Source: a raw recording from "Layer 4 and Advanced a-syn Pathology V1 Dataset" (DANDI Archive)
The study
Alpha-synuclein preformed fibrils, which seed Lewy-like aggregates, were injected into mouse primary visual cortex (V1). Neuronal calcium was then imaged in vivo, in layer 4 at 3-6 months after injection and, in another mouse line, at a more advanced stage.

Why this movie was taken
It is one of many recordings made to follow V1 activity, not chosen for what it shows. It is a spontaneous activity run, not a visual stimulation run, in live Scnn1a-Cre:GCaMP8s mouse 1151, 6 months after injection; the file does not say whether of fibrils or control. Two-photon imaging shows GCaMP8s, a calcium indicator mainly in layer 4 excitatory neurons; it brightens when they fire and does not label aggregates. Left: fluorescence, fixed contrast, gamma 0.8. Right: same field, dF/F above each pixel's 30th percentile in this clip, black 0% to white +92%; fine speckle is noise, embossed edges are tissue motion. The clip is 0-59.6 s, 150 frames 0.4 s apart, each averaging 4 raw frames (1195-1794 of 3000, at 10 Hz), so faster events are blurred. Frames were rigidly aligned (largest shift 5 px), shrunk and smoothed; bleaching is uncorrected. Scale not recorded; orientation may be rotated or mirrored.

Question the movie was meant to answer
Which cells, if any, change in calcium signal during a spontaneous run, when, where, and how much together?

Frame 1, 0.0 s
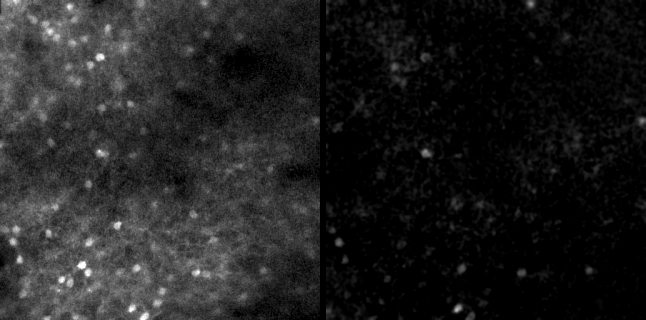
The tissue is primary visual cortex of a living mouse, where Scnn1a-Cre directs GCaMP8s mainly to layer 4 excitatory neurons. From other work, these cells receive thalamic input, excite one another and pass signals to upper layers, under tight control by local inhibitory cells that are unlabelled here. When a neuron fires, voltage-gated channels admit calcium, which binds GCaMP8s and brightens it until pumps clear the ion. With no visual stimulus being delivered, activity should reflect internal cortical drive and behavioural state. The wider study asks whether seeded alpha-synuclein aggregation alters such firing, but this mouse's fibril or control status is not given and aggregates are invisible.

At this moment the network is mostly quiet, with sparse activity. Many compact cell bodies glow amid a haze of neurites and out-of-focus cells, yet only a handful rise above their own baseline: one neuron near the centre of the close-up, and several scattered elsewhere, at modest amplitude. Steady brightness therefore probably reflects expression level, resting calcium or focus more than present firing. The dim tracts are probably vessel shadows or weakly labelled tissue. A single frame cannot say whether the active cells are starting or ending their transients, or whether they fire together.

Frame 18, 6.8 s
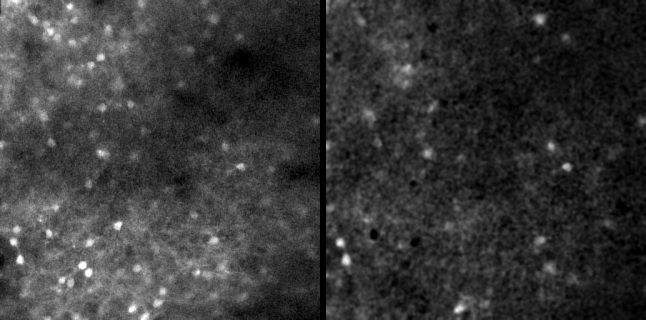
Layer 4 stays sparse and mostly asynchronous, with neurons taking turns rather than firing as one population. At the field's lateral edge, one neuron jumps at 3.2 s to a strong calcium level, peaks near 4.4-4.8 s and stays raised, while its close neighbour rises later and is bright by 6.8 s. A neuron at the lower margin has a shorter event between about 2 and 5 s. The central neuron fades by about 3 s and then brightens again, and a nearby cell lights only briefly near 1.2 s. Two neighbours across the field become active at the end. Lasting signals probably reflect repeated spikes or bursts, because single-spike GCaMP8s transients usually decay within about a second.

At 6.8 s the neuropil between cells also lifts modestly, and nearly all cell bodies brighten with it, partly because haze overlies them. In layer 2/3 of mouse V1, neuropil fluctuations unrelated to the stimulus are coherent across the cortical surface (PMC5519560), so this could be shared synaptic and axonal drive, perhaps from a change in arousal, but slight axial brain motion could do the same. A few cells look dark only because each is shown against its own clip-long baseline; their fluorescence does not fall, so they say nothing about selective recruitment. The staggered rises of adjacent cells do not show that one drives the other.

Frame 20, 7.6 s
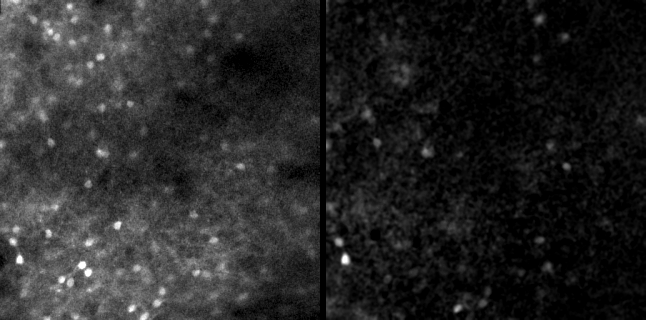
The shared lift ends: neuropil signal eases by 7.2 s and falls to near baseline across most of the field by 7.6 s, leaving a small set of active neurons. Most cell bodies lose fluorescence together with it, and few do the opposite. The cells that looked dark at 6.8 s barely change and simply stop standing out as the haze drops, so they give no sign of tissue moving back into focus. A waning burst of synaptic and axonal drive, or a small axial drift that dims everything alike, could each produce this fall.

Some changes do not follow the general fall. The lower cell of the lateral-edge pair stays strongly raised, even brightening, while its neighbour dims, so it is probably still spiking. Another small neuron brightens by 7.2 s and remains visible, and the central cell stays modestly raised. The two neighbours across the field fade, consistent with calcium clearance after firing stops, although they also lose the shared signal.

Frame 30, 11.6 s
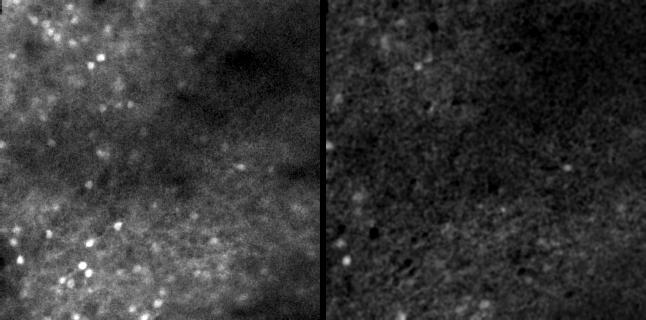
Layer 4 keeps passing activity among a few neurons rather than recruiting the population. At the field's lower margin, one neuron jumps from near baseline at 8.4 s to a strong calcium peak at 8.8-9.6 s, is still high beyond 10 s and has lost more than half of its rise by 11.6 s. This fast rise and long hold suggest a burst followed by continued spiking, then calcium clearance. One of the two neighbours across the field that fired near 6.8 s peaks again later, at about 9.6-10.4 s, so these two overlap without starting together. In the lateral-edge pair, the upper cell brightens as the lower dims at 8.4-8.8 s, then this reverses, arguing against a purely shared drive.

Two touching cells brighten by 10.8 s, although their edge-like signal at 9.6 s suggests motion contributes.

From 10.8 s the neuropil lifts broadly. Most somata brighten with it, but a minority dim as the image begins to shift sideways. Motion is therefore present, and some of the fading by 11.6 s may be loss of focus; a rise in shared input remains possible for the lift itself.

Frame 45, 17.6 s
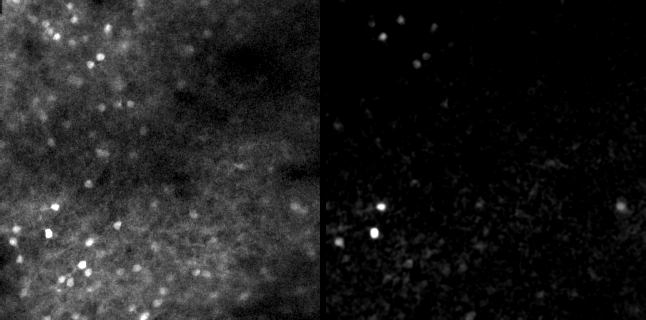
Layer 4 now raises several neurons in one step, and two neighbours give its strongest signals. One starts modestly at 14.4 s; the other, slightly further along, sits near baseline until 15.6 s. Both then surge in the same 0.4 s step at 16.0 s, joined by a cell near the far margin and, more weakly, by the upper cell of the lateral-edge pair. Neuropil hardly changes at that moment, so a focus shift alone is unlikely; common input could explain the step, although so few cells could also coincide by chance. Short streaks beside the first soma may be proximal dendrites filling with calcium. The two neighbours stay bright at 17.6 s, so they are probably spiking repeatedly. In another neighbouring pair, one cell is strong from 12.4 to 15.2 s; the second jumps at 14.8 s and outlasts it. The long-active lower cell of the lateral-edge pair has fallen quiet.

Neuropil signal peaks near 12.8 s, when the image is also displaced, eases, then drops abruptly by 17.6 s. Three upper somata rise briefly at 17.2 s and then sink with it; refocusing or brief joint firing could explain this. The strongest pair was bright before that drop, so its activity is more secure.

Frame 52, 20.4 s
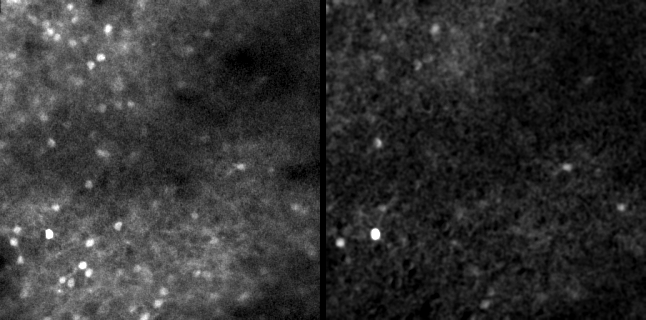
The two strongest neurons now part ways: one probably keeps spiking while its partner falls silent. The first stays at the top of the scale throughout, whereas the second fades in steps from 17.6 s and is barely above baseline by 20.4 s, as calcium clearance would produce. Their overlap was therefore brief, and any shared input did not hold them together.

Other neurons then take over. One soma emerges at 19.6 s and strengthens through 20.4 s, even as the surrounding haze dips at 20.0 s, so genuine firing is likely. Across the field, the neuron that fired near 6.8 and 10 s becomes clearer again over the same period, and a cell near the persistent neuron recovers after a dip.

Neuropil bottoms out at 18.0-18.4 s, then lifts almost everywhere by 19.2 s; axial motion and renewed synaptic drive both remain possible. The upper somata that rose at 17.2 s keep shrinking while the neuropil is still low, as calcium clearance after brief firing or a further focus drift would produce.

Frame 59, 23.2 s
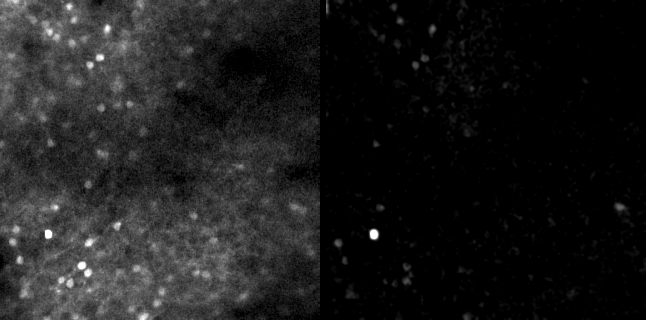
Layer 4 firing narrows back to one dominant neuron as the shorter events around it end. That neuron holds the top of the scale throughout, even when the surrounding haze collapses, so it is probably spiking repeatedly. The cell across the field peaks at 20.8 s, weakens through 21.6 s and is lost by 22.4 s. The soma that emerged at 19.6 s peaks at about 21.6 s, then fades to a trace. Both declines fit calcium clearance after firing slows. Two cells near the lower margin show a modest, brief rise around 21.2 s.

Neuropil swells to a broad peak at 22.4 s, then falls below baseline almost everywhere by 23.2 s, and nearly all cell bodies rise and fall with it. A cluster of somata looks dark at the peak mainly because the haze outshines their smaller relative change; only a few truly dip. Shared synaptic drive, haze overlying the cells or axial motion could each produce such a common swing. The cell near the dominant neuron that seemed to recover by 20.4 s dims, then rebounds at 22.4 s with this swing, so its earlier recovery may also be partly shared signal.

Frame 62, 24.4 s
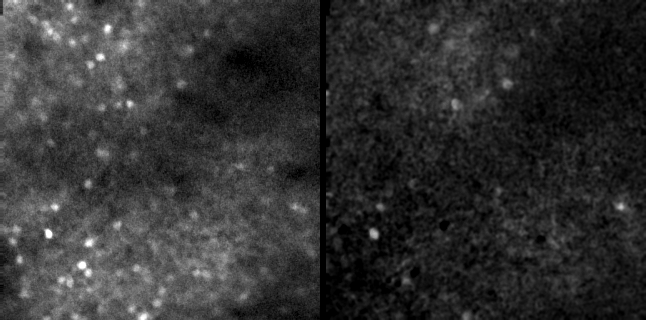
The dominant neuron finally begins to lose its calcium signal. It holds the top of the scale through 23.6 s, slips slightly at 24.0 s and is clearly lower by 24.4 s. Because it stayed bright through the previous neuropil swell, its spiking has probably slowed and pumps are clearing calcium, although a focus shift could add to the fall.

Two separate somata rise modestly together at 24.0 s, before the haze is fully up, and remain visible at 24.4 s. They may have begun firing, but could equally have moved into focus. The cell near the far margin stays active and strengthens at the end.

Neuropil signal sinks further at 23.6 s, returns faintly at 24.0 s and spreads almost everywhere by 24.4 s. Most somata brighten with it, so those that look dark are mainly outshone by the haze. The image is displaced again at 24.4 s, so brain motion accompanies this lift; shared synaptic drive remains possible, but population-wide firing is not shown.

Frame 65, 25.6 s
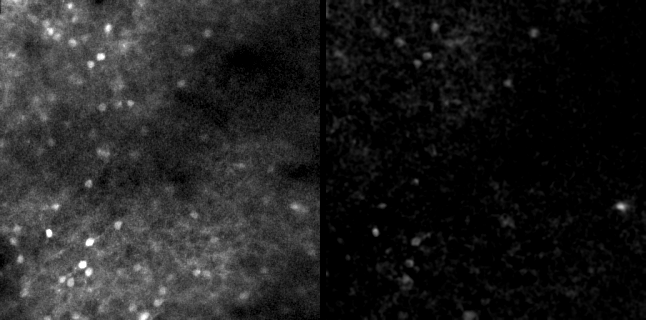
Layer 4 falls back to sparse activity, with the cell near the far margin now its strongest signal. That cell stays bright throughout while the surrounding neuropil drops, so it is probably still spiking. The formerly dominant neuron keeps dimming in steps and is only a small residual spot by 25.6 s, which supports slowed firing and calcium clearance.

The two somata that rose together now separate: one is already fading at 24.8 s and is lost by 25.6 s, while the other peaks at 24.8 s before declining. Their different time courses argue against one common drive or focus shift explaining both.

Two adjacent neurons emerge together at 24.8 s, are clearest at 25.2 s and ease by 25.6 s. Shared input is possible, but the image returns from its displacement over the same frames, so refocusing may contribute. As neuropil signal then falls almost everywhere, other somata show faintly, again without evidence of population firing.

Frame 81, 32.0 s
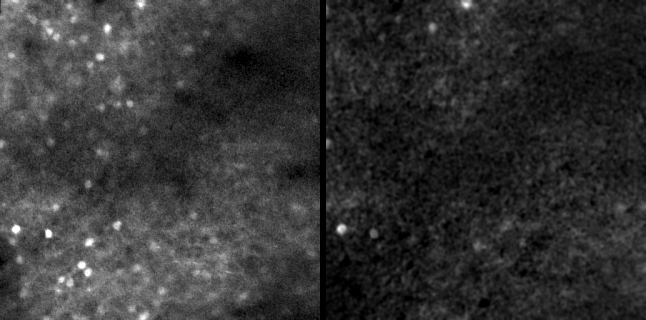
Layer 4 hands its activity to a new set of neurons. The cell near the far margin stays strong through 28.8 s, then drops to about half by 30.0 s and stays weak, hard to see in the returning haze, so its long spell of probable spiking has at least slowed. Elsewhere, one soma peaks at about 26.8-27.6 s and fades, while a broader, weaker spot is clearest at 28.8 s.

At 29.6 s three neurons step up together: a nearly invisible cell at the opposite edge, a distant soma at the upper margin, and the neuron that dominated until 24 s, which lies beside the edge cell. The neuropil has hardly risen then, and all three remain bright when it falls at 30.0 s, which favours real firing over one focus shift. Their common onset permits shared input but does not show it. They soon part: the formerly dominant neuron peaks at 30.8 s and wanes as the other two strengthen to 32.0 s.

Neuropil collapses by 30.0 s, then lifts broadly. Most somata brighten with it while the image position hardly changes, so shared drive, overlying haze or axial drift could contribute.

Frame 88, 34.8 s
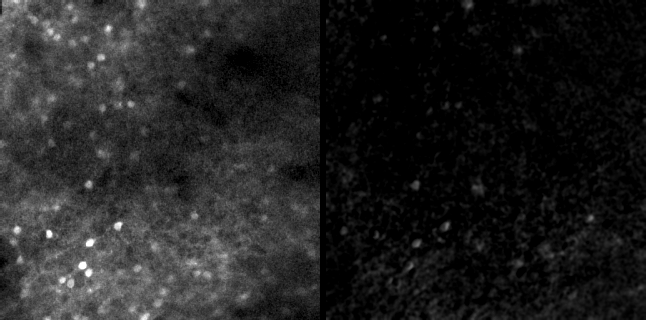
Layer 4's previous leaders fall quiet while one new neuron fires briefly. That neuron, toward the lower part of the field, begins to brighten at 32.0 s, reaches a strong calcium peak at 32.4 s, holds through 32.8 s, then fades in steps until almost lost by 34.8 s. Such a rise within about two frames and slower decline fit a short burst followed by calcium clearance. The edge neuron and upper-margin soma stay bright to 32.8 s, then both dim by 33.6 s. Neuropil falls with them, so shared loss of focus may contribute, but the edge neuron's continued decay favours slowed spiking.

As the haze drops, two cells closer to the edge neuron brighten modestly; one peaks at 34.0 s and eases, the other lasts slightly longer. Some somata that truly dimmed during the 32.4 s neuropil swell recover at the same time, and the image is strongly displaced at 32.4-32.8 s, so refocusing could explain much of this. By 34.8 s only weak, scattered signals remain, with no population firing.

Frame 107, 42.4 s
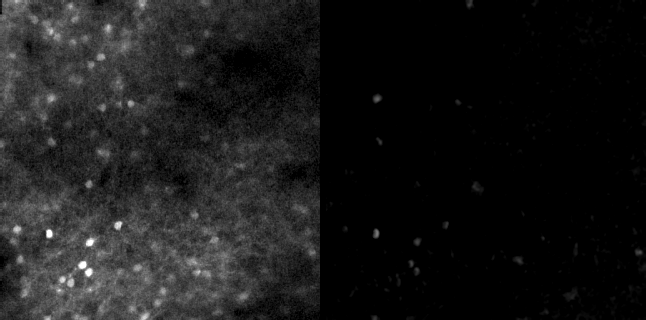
Layer 4 firing passes from one neuron in the bright lower cluster to a scattered set. The cluster neuron is raised at 36.0 s, dips at 37.2 s as neuropil falls everywhere, and is bright again at 38.4 s. Two bursts are possible, but the shared dip means focus may have shifted. By 40.0 s it has lost its signal. A separate soma rises at 38.4 s with short streaks at its sides, probably calcium-filled proximal dendrites. It holds its level until about 41.6 s although the haze soon hides it, so its activity outlasts a single brief burst.

Neuropil lifts broadly at 40.0 s while the image is displaced, again implicating motion, though synaptic drive may add to it. The neuron that dominated until 24 s climbs from baseline at 39.6 s to a strong peak at 40.4-40.8 s. Two widely separated somata join it by 41.2 s. When neuropil collapses by 42.4 s, the once-dominant neuron and one of the others remain clear, and the third, at the far edge, is faint. The two survivors are therefore probably genuinely firing; their overlap permits shared input without showing it.

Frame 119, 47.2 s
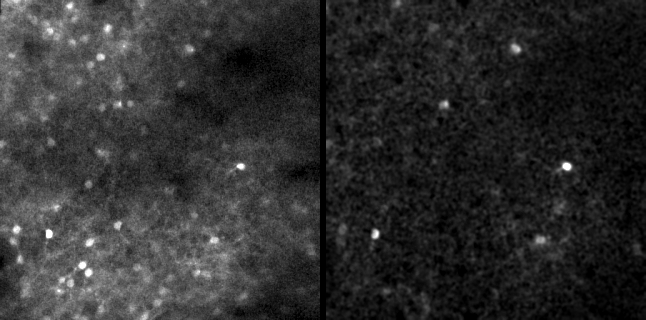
Layer 4 activity now settles on two widely separated neurons. Of the pair that survived the neuropil collapse, the once-dominant one near the lower cluster brightens from 44.0 s and stays raised, while the other fades by 44.0 s, so their overlap did not become lasting joint firing. The neuron across the field, active before near 7, 10 and 21 s, is barely visible at 44.8 s, jumps at 45.2 s and reaches the top of the scale by 45.6 s. A short streak beside its soma is probably a proximal dendrite filled with calcium. It remains bright through the neuropil collapse at 46.4 s, so it is probably spiking repeatedly.

Near the upper margin, one soma is modestly active from 44.0 to 46.4 s, then its neighbour is clearly brighter at 47.2 s as the first is lost. Another soma appears mainly when neuropil lifts, so its rise is less certain.

Neuropil rises at 44.0, 45.2 and 47.2 s and falls between, and nearly all somata follow it. The image hardly moves sideways during these swings, so sideways motion does not explain them; shared synaptic drive or axial drift could.

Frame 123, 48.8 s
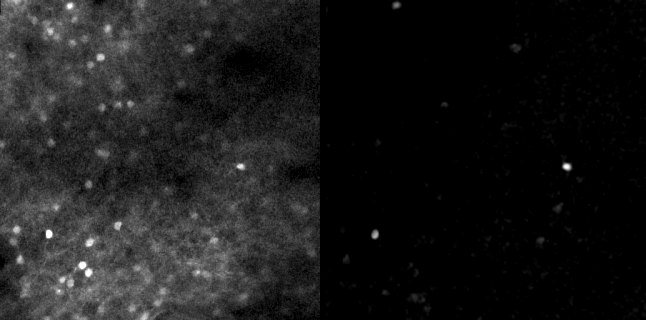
Layer 4 narrows to two widely separated neurons as weaker activity around them subsides. The neuron across the field stays near the top of the scale, while the one by the lower cluster remains strong but eases by 48.8 s. Because both outlast the neuropil's fall, they are probably still spiking. The first cell's dendritic streak fades and its bright area shrinks slightly, so its firing may be slowing, though a focus shift could also do this.

The soma near the upper margin that was bright at 47.2 s fades stepwise to a trace, as does another between it and the lower cluster. Both declines fit calcium clearance after firing, but they track the neuropil, so a shared loss of signal may add to them. In contrast, a soma at the extreme upper edge brightens to a peak at 47.6-48.0 s as the haze falls, then loses more than half its signal at 48.4 s. That suggests a brief burst, although motion at the edge makes this less secure.

Neuropil drops in stages to below baseline almost everywhere by 48.8 s, from waning shared input, axial drift or both.

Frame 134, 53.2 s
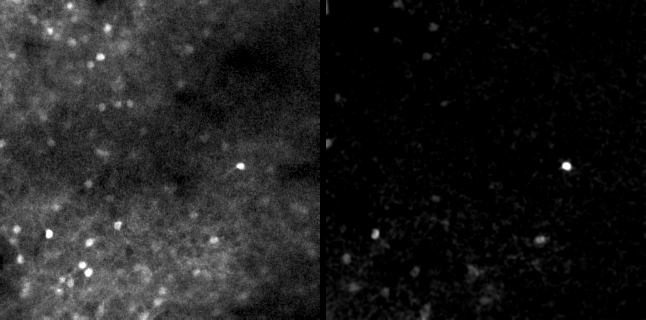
Layer 4's two active neurons recover together, then diverge. Both dim by 49.6 s as neuropil sinks below baseline, and both brighten by 50.4-50.8 s. The neuron across the field then stays at the top of the scale through 53.2 s, so it is probably still spiking, and the slowing suggested at 48.8 s was at most a pause. Its partner peaks at 50.8 s, dips by 51.6 s, recovers near 52.8 s and is lower again at 53.2 s. Those swings partly follow the neuropil, so continued irregular spiking and a shared signal are hard to separate. Their joint recovery could reflect common input, but neuropil lifts at the same time.

Two further somata join. One in the upper part of the field rises from a trace at 50.4 s to a peak at 50.8-51.2 s, then fades by 53.2 s. Because it stays bright when neuropil falls at 51.6 s, a brief burst is likely. Another, below the dominant neuron, is clear by 50.4 s and still visible at 53.2 s.

Neuropil lifts again at 52.4 s and falls by 53.2 s while the alignment offset persists, so lateral displacement alone does not explain these swings; axial motion or synaptic drive could.

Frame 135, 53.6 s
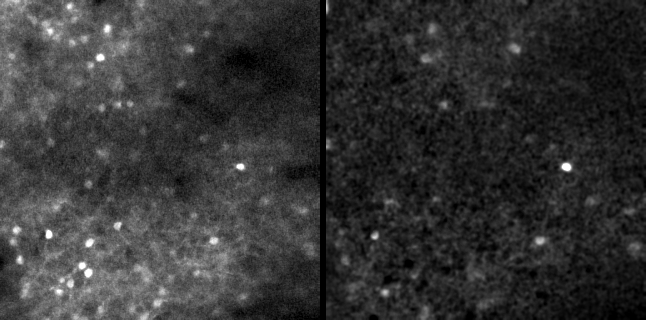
Layer 4 keeps the same dominant neuron while a shared signal lifts across the field within 0.4 s. That neuron stays at the top of the scale before and during the lift, so it is probably still spiking. The soma below it brightens. The partner near the lower cluster shrinks to a smaller spot even as the surrounding haze rises, which fits continued calcium clearance, although a focus change could also trim it.

In the upper part of the field, one soma goes from near baseline to a clear signal, and a few others there strengthen less. One frame cannot separate the start of firing from movement into focus, because neuropil rises at the same time. Nearly all cell bodies brighten with it and essentially none dims, including in the bright lower cluster, and the image stays where it was. A common rise of this kind could come from shared synaptic drive, haze overlying the cells or axial motion, and does not by itself show population-wide firing.

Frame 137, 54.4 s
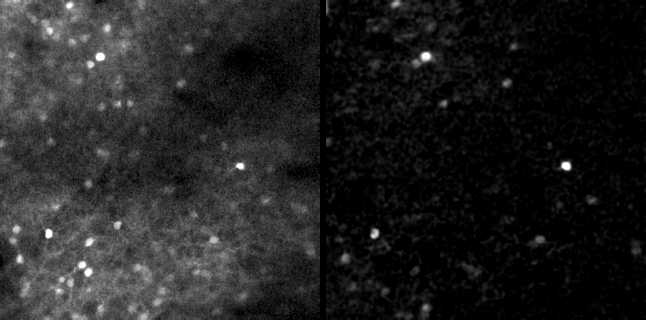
Layer 4 now shows its broadest joint step: within the 0.4 s ending at 54.0 s about seven somata brighten together, mostly in the upper field, more than independent timing would predict. The strongest is the upper neuron that burst near 51 s, which climbs from a modest signal at 53.6 s to join the dominant neuron near the top of the scale, and stays there as neuropil drops to near baseline by 54.4 s. A burst with continued spiking is therefore likely. Haze and image position change little during the step, so common input is plausible, but a brief axial shift cannot be excluded for the weaker cells. The burst neuron's adjacent cell rises more weakly and is clearest at 54.4 s.

Most of the others are brief. Another upper soma peaks at 54.0 s and eases, and the one that emerged at 53.6 s has already dimmed, so these cells do not share one time course. The soma below the dominant neuron also declines, consistent with calcium clearance or loss of the shared signal.

The dominant neuron's earlier partner regains size and brightness, so its shrinkage at 53.6 s was not simply continued clearance; focus shift or renewed spiking is more likely.

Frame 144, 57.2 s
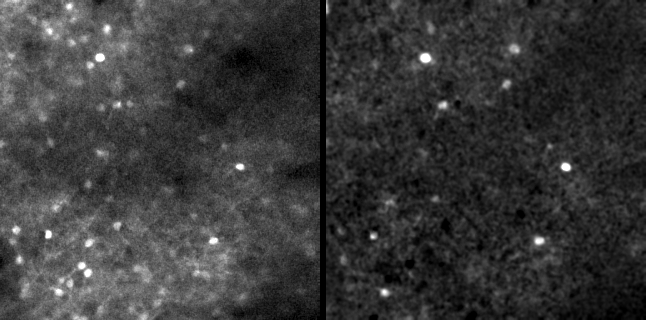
Layer 4 now holds two strongly active neurons while a third joins them. The dominant neuron stays at the top of the scale throughout. The upper neuron that burst at 54.0 s dips slightly at 54.8-55.2 s, then returns to full brightness from 56.0 s, so its spiking probably paused and resumed. The soma below the dominant neuron is modest until 56.0 s, then climbs from 56.4 s to a strong signal by 57.2 s. Because that climb begins while neuropil is still low, renewed firing is likely. The partner near the lower cluster fades in steps, consistent with slowed spiking and calcium clearance.

Beside the dominant neuron, a small faint spot brightens around 55.2-56.8 s. It is probably the neighbouring cell that was active with it at 6.8 s.

Neuropil lifts broadly only at 57.2 s, and somata generally brighten with it, three upper ones strongly. Two of these had faded with neuropil by 55.2 s, so a shared signal or axial motion is a strong candidate, though joint firing remains possible.

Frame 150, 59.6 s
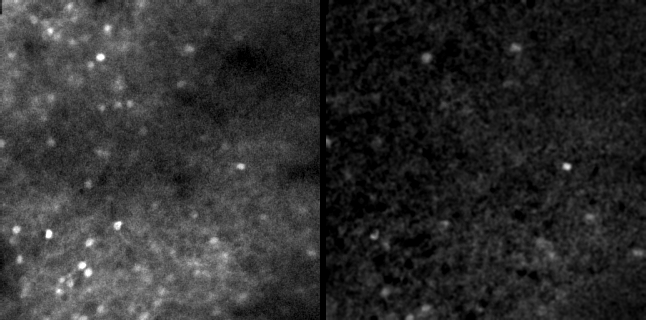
Layer 4 ends the clip by quieting as its leading neurons lose calcium at different times. Several lower-cluster somata, and the long-active partner beside them, dip at 57.6 s as the frame blurs, probably from motion. The soma below the dominant neuron falls first, from strong at 57.2 s to weak by 58.4 s and faint by 58.8 s. Much of that drop comes while neuropil is still raised, so its renewed firing was probably brief. The upper burst neuron stays strong through 58.4 s, then declines stepwise to under half the scale by 59.6 s, consistent with slowed spiking and calcium clearance. Its neighbour below peaks near 57.6 s and is almost lost by 58.8 s. The dominant neuron dims at 58.8 s, partly rebounds at 59.2 s and ends at roughly three quarters of the scale, still the clearest signal.

Another upper soma instead peaks at 58.8 s before easing, arguing against focus loss alone. Neuropil wanes overall, with an alignment shift near 58.8 s, so motion may still contribute. Across the clip, sparse, overlapping activity moves among neurons, with occasional small groups stepping up together but without clear population-wide firing; it cannot be linked to alpha-synuclein here.

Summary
Layer 4 excitatory neurons normally combine thalamic input with recurrent excitation, held in check by inhibition. Spiking admits calcium, which brightens GCaMP8s until pumps clear it. With no visual stimulus delivered, this network showed sparse activity that moved among neurons. A few cells were modestly active at 0 s. At 16.0 s two neighbours and a far-margin cell stepped up together; one neighbour stayed at the top of the scale until about 24 s, then decayed in steps, while the far-margin cell was strong until about 28.8 s. At 29.6 s an edge neuron, an upper-margin cell and the once-dominant neuron rose together. The once-dominant neuron was active again from 40.4 s, and from 45.2 s a neuron across the field, already briefly active near 7, 10 and 21 s, led to the end. An upper neuron joined from 54.0 s. By 59.6 s the upper neuron had faded well below its peak and the leader to about three quarters of the scale. Long signals probably reflect repeated spiking, and stepwise declines calcium clearance. Neuropil swelled and fell repeatedly, and nearly all somata usually followed it. Some swells came with image displacement (12.8, 32.4, 40.0 s), others without (6.8, 47.2, 53.6 s), so shared synaptic drive and axial motion both remain possible.

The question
The movie answers this partly. It clearly shows that individual neurons change: one toward the lower cluster (20.4 s), an edge neuron (32.0 s) and one across the field (53.2 s, weaker at 59.6 s) stand out from their own baselines, and their timing is resolved to about 0.4 s. Their strongest events outlast neuropil drops, so focus change alone is unlikely. How much cells act together is only partly settled. Active cells usually start and stop separately, and pair correlations are weak once local and field-wide signal is removed (median about 0.05). Small groups do step up within one frame, at 16.0, 29.6 and 54.0 s; only the last, with about seven of 82 somata, exceeds what independent timing predicts, and an axial shift cannot be excluded. No clear population-wide firing appears. Spike counts and any effect of alpha-synuclein cannot be determined here.

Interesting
1. The neuron leading at 20.4 s and the one leading at 53.2 s are active together at both times. Across this clip, though, their correlation (about 0.3) is matched or exceeded by a quarter of time-shifted traces, so there is no evidence here of a recurring ensemble. Their identity is fairly sure. Test pairwise correlations across the whole recording.

2. Some neurons stay bright for many seconds, far longer than a single-spike GCaMP8s transient. This could mean prolonged bursting or slow calcium clearance. I am confident of the duration but not the cause. Test with targeted electrical recording during imaging, and compare known fibril and control mice.

3. Several lower-cluster somata are bright in every frame shown yet show little rise in dF/F. They could have high expression, raised resting calcium or steady firing hidden by the percentile baseline; that baseline is clearly raised for the neuron leading at 20.4 s, which looks dark when merely quiet. The pattern is fairly sure, its meaning unknown. Test with a calcium-independent reference label or lifetime-based calcium measurement, then stain for phosphorylated alpha-synuclein in the same cells.

